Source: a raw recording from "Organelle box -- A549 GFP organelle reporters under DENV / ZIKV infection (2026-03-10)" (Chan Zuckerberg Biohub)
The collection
Live A549 human lung adenocarcinoma cells, each well carrying one GFP-tagged organelle marker (NPM1, H2BC21, ACTB, SLC3A2 or G3BP1), were imaged in 3D every 6 h on a spinning-disk confocal under four conditions: two uninfected replicate wells, Dengue virus and Zika virus. It allows organelles and cell shape to be compared with and without infection.

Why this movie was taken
It is one field of an uninfected control, well B2, for the chromatin marker; nobody chose it for what it shows. Left panel: GFP-tagged H2BC21, a histone H2B marking chromatin, as a maximum projection that may not span the cells' whole depth, shown with gamma 0.7 and fixed contrast; the brightest parts can saturate. Right panel: label-free phase of the same field, one plane, reconstructed from brightfield. Scale 0.353 µm per pixel. There are only 4 frames, at 0, 6, 12 and 18 h after the first; filming began a few hours after virus was added to the infected wells. Cells can move, divide or detach unseen between frames. Bleaching, drift and focus were not corrected.

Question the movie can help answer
Without virus, what do the number, position, shape and chromatin appearance of the nuclei, and the cells in phase, look like at each time point, and what, if anything, differs between them?

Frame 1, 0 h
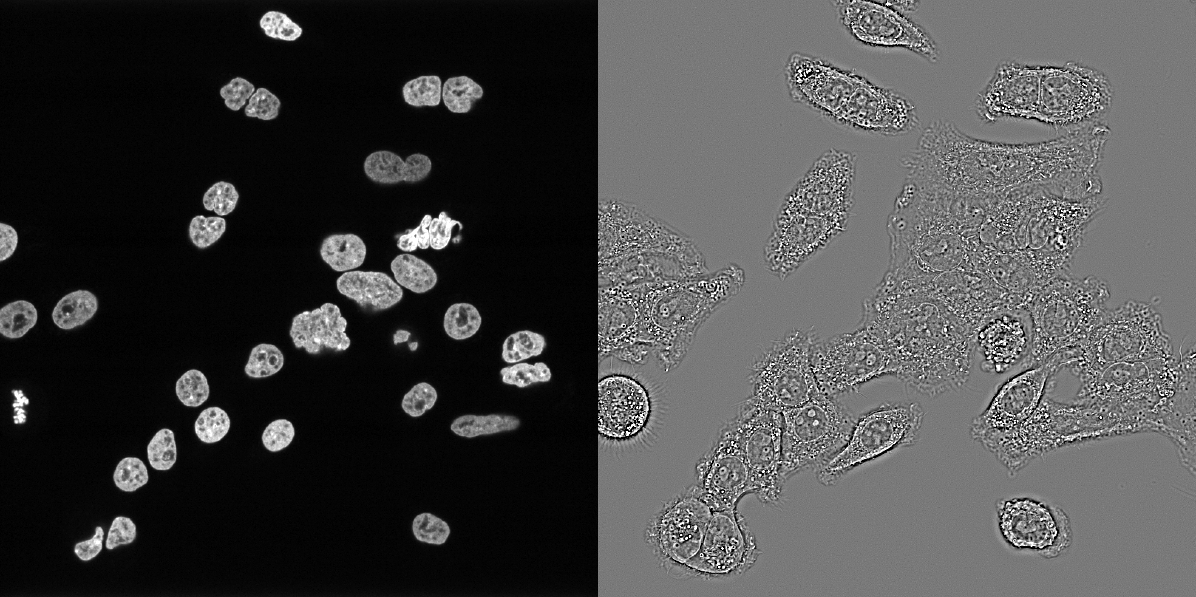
These are A549 cells, an epithelial lung adenocarcinoma line, growing without virus and dividing as they spread over the substrate. GFP-H2BC21 is built into nucleosomes, so its signal follows DNA packing: open chromatin is dim, heterochromatin brighter, condensed mitotic or dying chromatin brightest, and nucleoli show as dark holes. This well gives the baseline against which Dengue or Zika effects on nuclei can be judged.

The culture is now subconfluent, with flat islands in contact, some isolated cells and open space to grow into. Of roughly 30 nuclei, most are smooth ovals with clear nucleoli, as expected of interphase. One cell at the left edge is in mitosis: its chromosomes form a compact bright bar about 13 µm long, probably a metaphase plate seen edge-on, and phase shows it rounded up to about 22 µm with fine retraction fibres. Several nuclei lie in close pairs. Phase shows a border running between the nuclei of the upper-right pair and of the lower-left tip pair, so these are probably adherent sister cells; in other pairs no border is resolved, and binucleate cells remain possible.

The nuclei are not uniform even without virus. One is bilobed. One large and many-lobed nucleus, and one bright and folded with a trailing strand, each carry about 2.6 times the median H2B signal; polyploidy after faulty segregation could explain this, though GFP expression also varies between cells. Two small chromatin pieces lie within a round, granular, blebbed cell. It may be dying, but this chromatin is no brighter than in interphase nuclei, so condensation is not shown.

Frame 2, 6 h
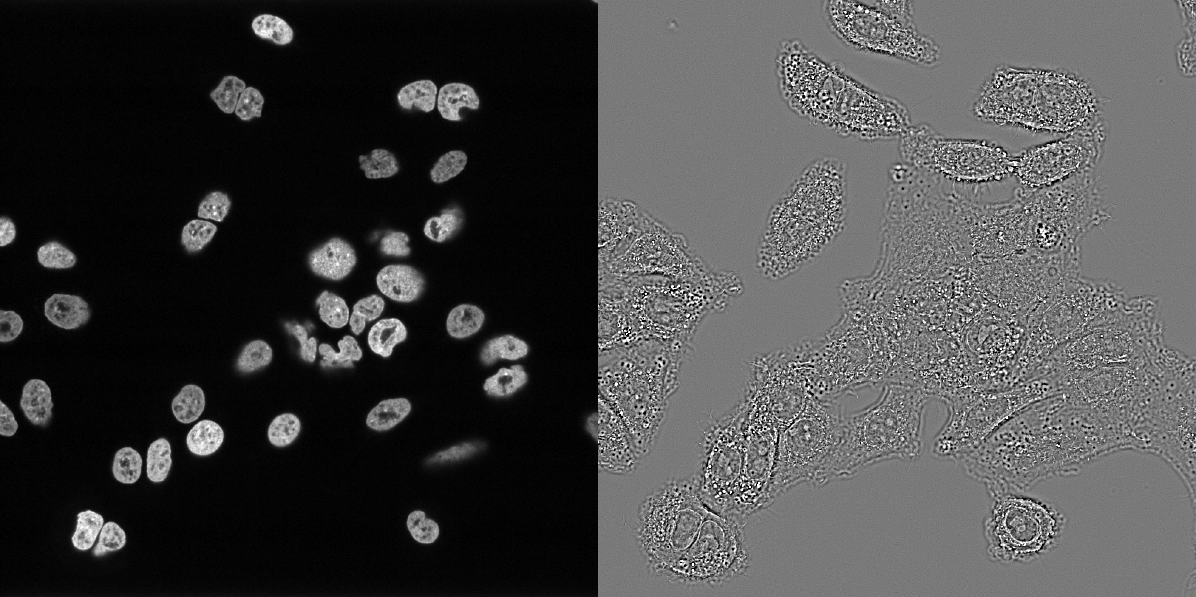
The culture is growing: cells have divided and the central island has spread into open space, while the nuclei rise from about 30 to the high 30s, though migration may add some. The metaphase cell at the left edge has probably divided and flattened, since two interphase nuclei now lie in spread cells there. The bilobed nucleus has been replaced by two nuclei in compact cells still touching tip to tip. They are nearly equal in size and H2B signal, and together hold about what the bilobed nucleus held, which suggests an unseen mitosis with even partition.

In the central island, the large many-lobed nucleus is gone and a crowd of small, bent or notched nuclei lies nearby. The large oval nucleus beside it cannot be followed either, so the crowd may descend from more than one parent. Abnormal division of a polyploid cell could produce it, but ordinary mitoses, refolding or migration between frames could too. The bright folded nucleus is also no longer recognisable. Where the round granular cell sat, there is now a bright notched nucleus with open chromatin beside vesicle-rich cytoplasm. That cell may therefore have flattened again in place rather than died, or a neighbour may have covered its site. Several nuclear pairs persist, and a border still separates the nuclei of the tip pair, so close pairing alone does not show binucleate cells.

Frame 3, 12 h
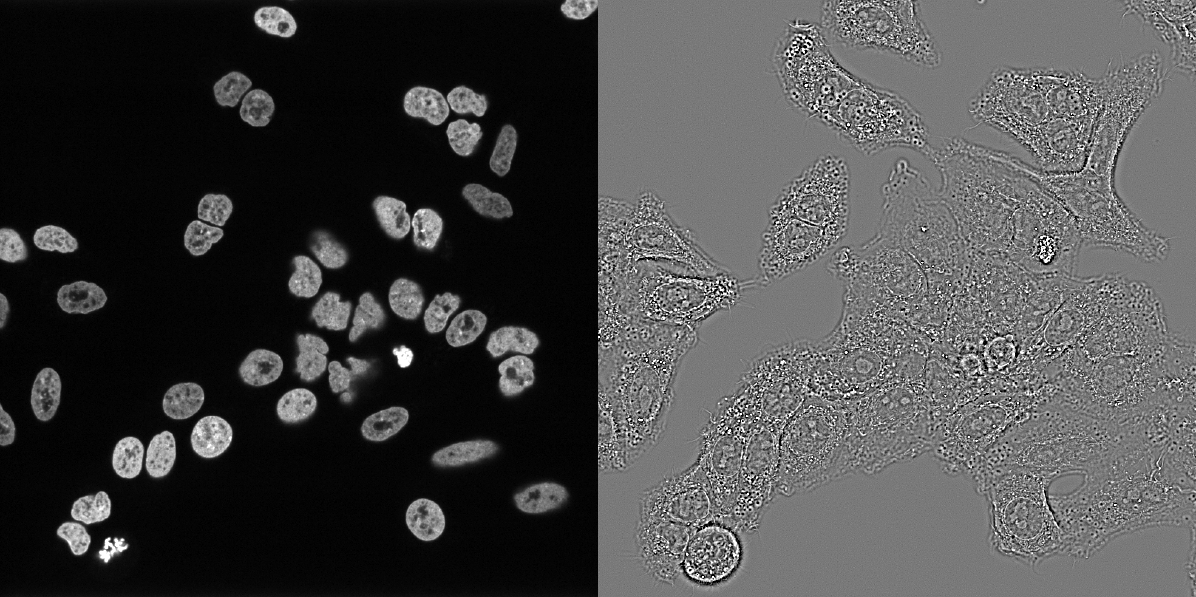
The culture keeps growing, and this interval shows division and probable death without virus. At the lower-left tip of the island, a cell has rounded up and its chromosomes are condensed into a bright, ragged cluster, as in prometaphase. Two interphase nuclei lie beside it where there was one pair before, so an unseen division or an arrival must account for the third set of chromatin. In the upper-right pair, one large nucleus remains while two smaller ones replace its partner, so one cell has probably divided without the other. Nuclei sharing one cytoplasm would be expected to enter mitosis together, so this pair was probably two cells. A line also separates the nuclei of the isolated pair in phase, again favouring tightly joined cells over a binucleate one.

In the central island, a small, dense, knobbly chromatin mass, as bright as mitotic chromosomes, now sits in a round refractile body about 10 µm wide, with a smaller body beside it. The rounded mitotic cell at the tip is about twice as wide, so a pyknotic, dying cell is more likely than a small mitosis. Lobed, notched nuclei nearby persist, one with a small separate fragment resembling a micronucleus, so this irregularity is not merely transient.

Interphase nuclei rise from about 38 to 42. The round cell below the island has flattened against the spreading sheet, and its nucleus has grown from about 110 to 180 µm² and rounded up, consistent with spreading, growth through the cell cycle, or both.

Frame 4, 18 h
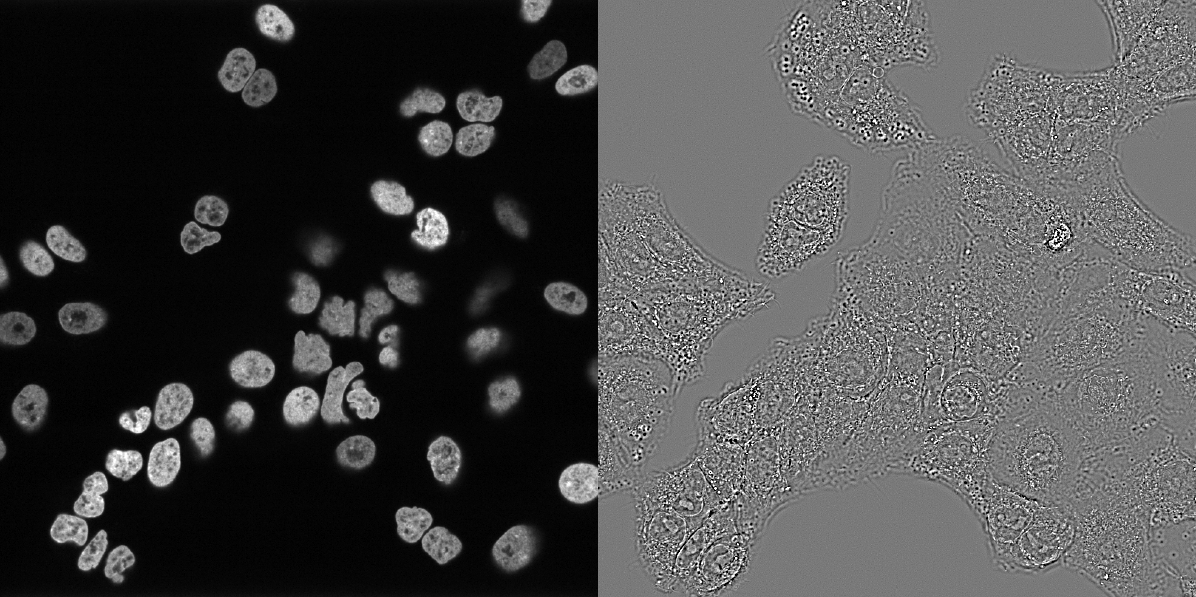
The culture is still proliferating, with interphase nuclei rising from about 42 to the low or mid 50s, some of them probably arrivals at the right edge. The prometaphase cell at the island's lower-left tip has evidently divided: two narrow nuclei now lie side by side there, their chromatin decondensed, and the rounded cell has flattened. Just above, six nuclei replace four, below the island a pair replaces the single round nucleus, and the upper-right group now holds four nuclei, with a border in phase between its two pairs. The second cell of that group has probably divided too, up to 6 h after the first showed its daughters.

The dense chromatin mass in the central island is gone. Two small, partly blurred nuclei with open chromatin lie close to its site. They could be daughters of a small mitosis, but the narrowness of the earlier body still favours a corpse since cleared. Neighbouring nuclei remain notched. One is long and bent, and curves around a round body about 10–12 µm wide that holds a lobed nucleus. A crescent nucleus around an enclosed cell is typical of entosis (PMC10907354), so a cell-in-cell figure is possible here; one phase plane cannot show whether the round cell is inside, on top of or merely beside its neighbour.

No condensed mitotic chromosomes are visible now. The isolated cell pair still shows a line between its nuclei, so binucleation is not supported. Several blurred, dim nuclei probably lie partly outside the imaged depth, so their dimness need not mean chromatin loss.

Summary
These uninfected A549 cells cycle, spread and knit into epithelial-like islands, while GFP-H2BC21 in nucleosomes reports how their DNA is packed. At 0 h, islands and isolated cells hold about 30 nuclei, mostly smooth ovals with nucleoli, and one rounded cell carries a metaphase-like chromosome bar. By 6 h, flat interphase cells occupy its place, the central island has spread, and a crowd of bent, notched nuclei lies near the former site of a large lobed one. At 12 h, a cell at the lower-left tip is rounded with prometaphase-like chromosomes, the upper-right pair has become three nuclei, and a dense chromatin mass sits in the central island in a body half as wide as a mitotic cell, so probably a dying cell. By 18 h, the tip cell has evidently divided, the upper-right group holds four nuclei, and the dense mass is gone. Nuclei now number in the low or mid 50s. If migration were negligible, that would imply doubling in roughly 23 h, close to the 21 h between mitoses measured in A549 elsewhere (PMC4964947), but arrivals and departures make this only a rough guide.

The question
The movie answers this partly. All four frames show nuclei increasing in number (about 30, 38, 42, then low or mid 50s) and cells spreading from roughly half of the field to about 70%. Most nuclei remain oval, with textured chromatin and nucleoli; condensed mitotic chromatin is clearest at 0 and 12 h. Lobed or notched nuclei occur throughout, and in other uninfected fields too, so irregular shape alone cannot indicate infection. Close pairs of nuclei need not be binucleate cells: phase shows a line between several of them, and the upper-right pair seems to have divided one cell at a time. Six-hour gaps hide lineages and deaths; focus, depth and bleaching limit brightness comparisons. One field cannot establish the normal range or any viral effect.

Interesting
1. Lobed, notched nuclei remain clustered in the central island from 6 to 18 h. They could descend from one or more large, perhaps polyploid cells after faulty segregation, or be distorted by crowding. At 18 h one bends like a crescent around a small round body with its own lobed nucleus, as in entosis (PMC10907354). The persistence is fairly clear, the origin and the cell-in-cell reading are guesses. Imaging every 5–10 min in 3D, with membrane and lamin staining and DNA content measurement, would separate these.

2. A compact refractile body sits against or close to a nucleus in the upper central island at 6, 12 and 18 h, and refractile granules already lie beside the trailing strand of the bright folded nucleus at 0 h; the neighbouring nucleus is notched at 18 h. It could be engulfed debris or a vacuole indenting the nucleus. I am moderately sure it is the same body, unsure what it is. Lysosome and membrane dyes with 3D imaging would test this.

3. The upper-left cell or cell pair is granular from the start, shows larger vesicles from 6 h, and has conspicuous ones along its margin by 18 h. These may be lipid droplets, swollen endosomes or multilamellar bodies, which long-term culture promotes in A549 (PMC5085087), or signs of stress; flattening and focus may also make them easier to see. Their appearance is clear, their identity unknown. Neutral-lipid and LAMP1 staining, plus longer tracking, would distinguish them.

